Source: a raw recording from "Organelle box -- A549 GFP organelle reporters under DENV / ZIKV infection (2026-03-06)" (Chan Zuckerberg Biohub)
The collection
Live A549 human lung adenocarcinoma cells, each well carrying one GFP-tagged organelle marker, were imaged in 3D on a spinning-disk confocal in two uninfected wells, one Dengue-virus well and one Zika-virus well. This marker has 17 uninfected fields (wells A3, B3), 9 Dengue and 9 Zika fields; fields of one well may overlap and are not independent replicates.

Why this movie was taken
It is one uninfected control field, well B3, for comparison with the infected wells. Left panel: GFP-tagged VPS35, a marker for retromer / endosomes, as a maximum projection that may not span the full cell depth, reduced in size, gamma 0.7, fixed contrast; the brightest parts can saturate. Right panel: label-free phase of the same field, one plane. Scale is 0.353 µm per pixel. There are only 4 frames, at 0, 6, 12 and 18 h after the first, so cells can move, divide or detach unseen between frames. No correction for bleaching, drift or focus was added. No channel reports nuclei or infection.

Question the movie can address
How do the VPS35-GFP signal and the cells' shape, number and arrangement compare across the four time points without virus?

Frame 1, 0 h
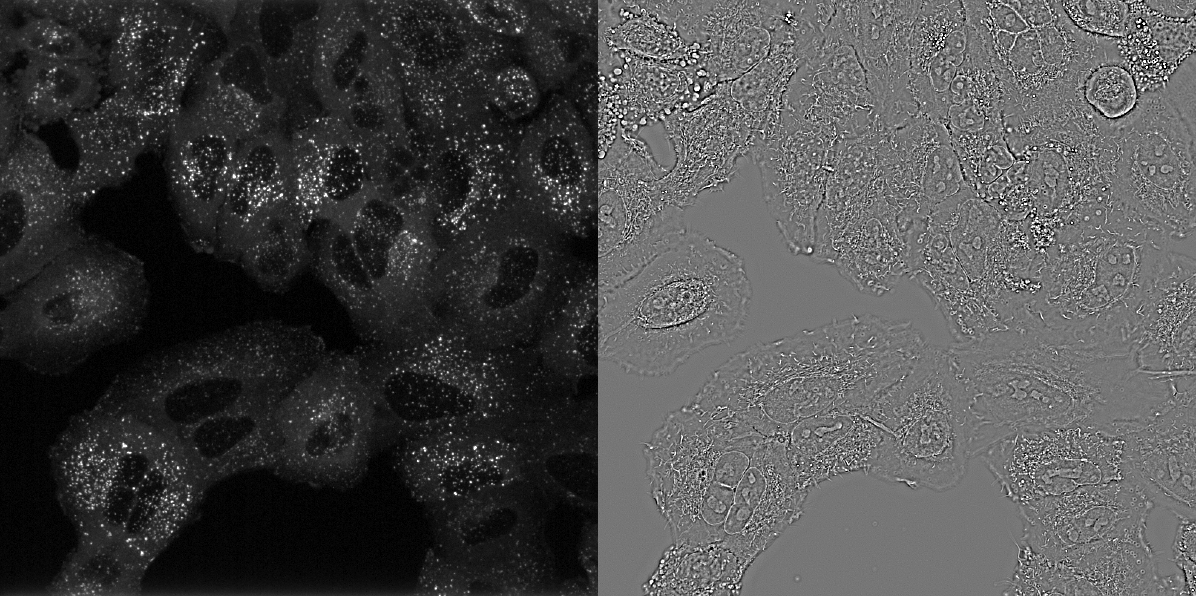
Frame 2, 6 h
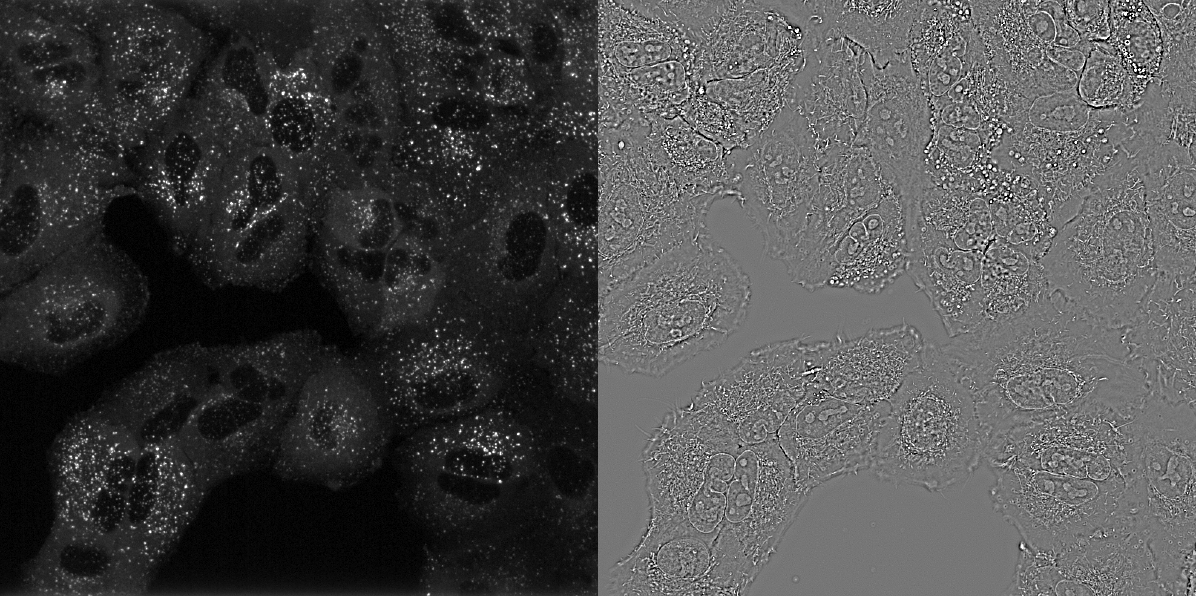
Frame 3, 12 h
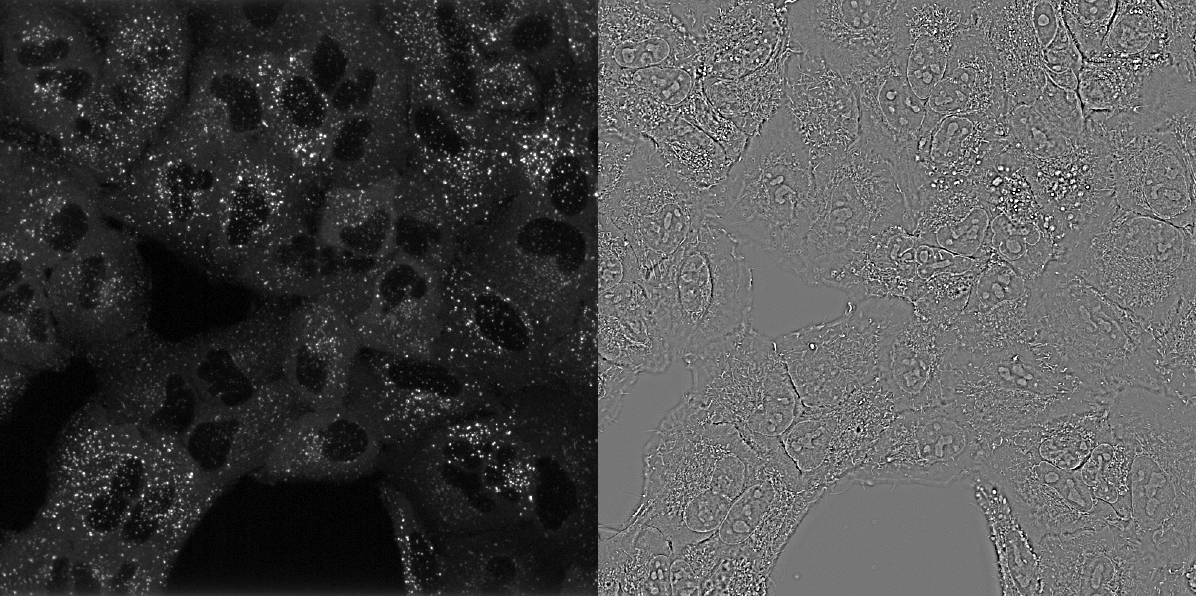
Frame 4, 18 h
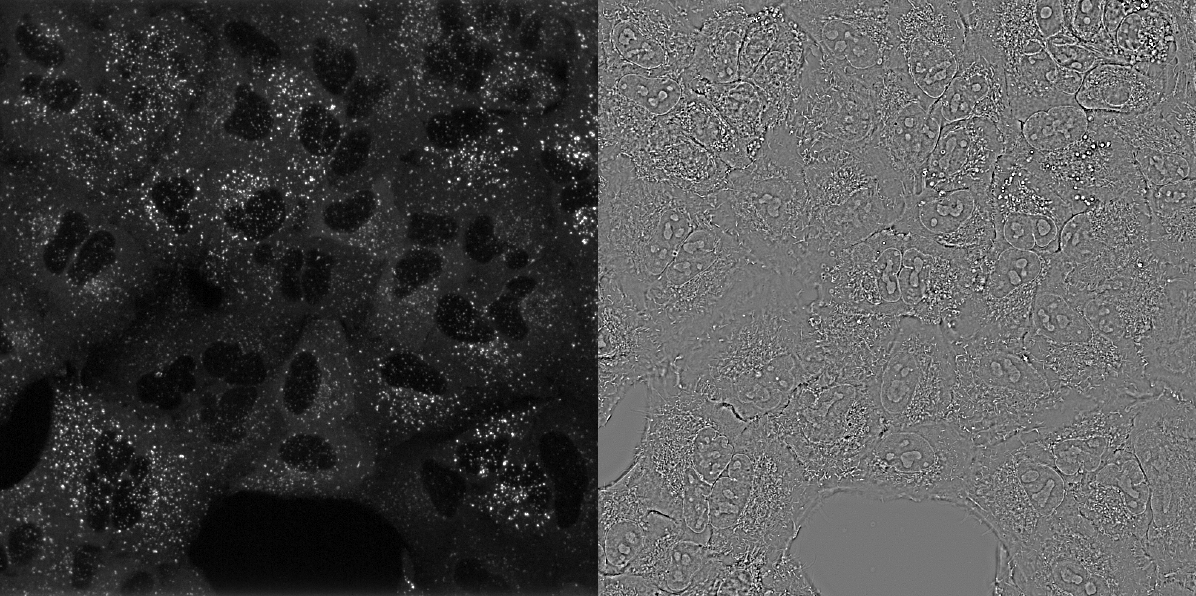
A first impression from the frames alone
A fine-puncta, high-haze retromer pattern goes from one cell to a persistent pair, as if inherited. Frames: at 0 h one cell beside a large nucleus has raised VPS35-GFP haze and a tight patch of fine puncta, unlike the coarse bright puncta of nearby cells. At 6 h two adjoining cells show this pattern, each with its own juxtanuclear patch, and both keep it at 12 and 18 h. Inference: the cell probably divided between 0 and 6 h and passed on a heritable balance of cytosolic to endosomal retromer, or of expression. If so, the coarse pattern of the lower-right pair would be a second inherited state. The division itself was not seen, and a similar neighbour could have moved in.

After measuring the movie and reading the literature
One hazy VPS35 cell probably divides into two
One cell with a bright cytoplasmic haze of a tagged endosome protein probably divided between two pictures, and both presumed daughters stayed hazy for 12 hours, as ordinary sharing of a cell's contents would give.

The decisive tests cannot be run here: no frames between 0 and 6 h, no DNA label, no stain for total retromer. The sister comparison limited to the two divisions actually seen is not significant (combined p 0.065). What follows is therefore one family of cells plus modest support.

The first reader saw one hazy VPS35-GFP cell become two. That is real in 1 of 1 family followed: one such cell at 0 h, two adjoining ones at 6, 12 and 18 h. Haze stays at 0.071-0.093 in the pair against 0.084-0.105 in the mother and 0.040-0.054 in the touching low-haze cell. At 18 h the two rank 2nd and 3rd of 42 rings; at 12 h 1st and only 9th of 35. Some coarse cells have comparable haze.

Two parts of the description fail. The puncta are not finer: their width is the same, resolution-limited, in every cell; they are dimmer than in coarse cells. And the pattern is not handed on whole: punctate signal drops by about a third to a half from the mother's patch to the daughters while haze holds.

Division is likely, not seen. A 285 µm² nucleus gives way to two of 137 and 152 µm², and the half-each relation survives moving all outlines by 2 pixels. Phase shows one outline, then two facing each other in the mother's territory. The projection could raise haze in a rounded cell but could not make a second nucleus.

Elsewhere in the same well, 2 of 2 telophases gave daughters resembling their mothers by eye. A further probable division in the main movie gave two alike cells. Across these 4 divisions sisters matched better than 905 neighbour pairs in punctate signal (0.14 vs 0.52, p 0.008) and spot amplitude (0.18 vs 0.41, p 0.038), but not in haze (0.15 vs 0.27, p 0.13). Dropping the target pair, chosen for its likeness, leaves p 0.026, 0.041 and 0.30. In the seen divisions 3 of 4 daughters lost haze relative to the mother, and one sister pair differed by 0.56 ln units. Inheritance of haze is thus not shown as a rule.

Mechanism is untested. Sharing of protein and endosomes at cytokinesis is enough. The nearest paper I opened, on sister-cell correlation of reporter levels, explains it by partitioning and transmitted activity; another finds endosomes shared unequally. Only the instance is new. Verdict: a probable division with ordinary family resemblance; low interest.

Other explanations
(1) A similar neighbour moved in: about 9%. For: 6 h gaps; a coarse cell just above the mother has comparable haze (0.086). Against: about halved nuclear area, shared territory; by eye no other cell of this pattern was adjacent at 0 h.
(2) Mother already binucleate or two overlapping cells: about 3%. For: the nucleus is large and bilobed. Against: one phase outline.
(3) A regulated heritable cytosol-to-endosome balance: about 6%. For: sister likeness in punctate signal, 4 divisions. Against: punctate signal fell while haze held in the target family, i.e. the balance changed; haze likeness not shown; 12 h is probably under one cell cycle (established knowledge).
(4) Shared local environment or illumination: contributes little. Median |ln| for near pairs (45-90 px) 0.21/0.43/0.30 vs distant 0.24/0.48/0.39; the touching low-haze cell stays at about half the haze or somewhat more.
(5) Projection artefact: the maximum projection raises haze in thick cells and can add up puncta from different depths, so rounding after division could raise haze at 6 h. It cannot produce the second nucleus, and is less likely at 18 h when cells are spread, but cell height is not measured.

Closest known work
Nearest: PMC6418128 (opened, passages read). Sister mouse ES cells have strongly correlated reporter levels after division, explained by partitioning of reporter protein and mRNA, and mothers transmit mean activity. It notes that related cells also share a microenvironment, which may be indistinguishable, and cites protein-level memory of 1-3 cell cycles in H1299 lung carcinoma cells (Sigal 2006, not opened). Same: daughters resemble mother and each other. Differs: transcription reporters, not retromer.
PMC3056740 (opened, passages read). Quantum-dot-loaded endosomes in U2-OS cells split 0.71:0.29 on average. Same: endosome inheritance. Differs: loaded vesicles, flow cytometry, and unequal sharing, which warns against assuming equal halves.
Searches on VPS35/retromer with mitosis or inheritance: no paper on sister-cell VPS35 patterns among titles and openings.
What is left as new: only the instance, VPS35-GFP haze in one A549 family, with 2 supporting telophases.

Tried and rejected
Punctum size as a trait: rejected, same resolution-limited width everywhere. Low-haze neighbour's two later nuclei as a further sister pair: not used, one was missing from the automatic pool, so sister pairs were not collected exhaustively. Adjacent similar pair in uninfected1_6: already two cells at 0 h, kinship unknown. Lower-right coarse pair as a 'second inherited state': no division identified, not testable. Test limits: seen pairs at 18 h and the 6 h target pair used hand outlines while neighbours used automatic rings; neighbour pairs recur across frames and include lobes of one nucleus and mis-segmented dark areas; three measures were tested, and after correction only punctate signal (0.008 x 3 = 0.024, n = 4) stays below 0.05. First run of the comparison gave no output and was rewritten.

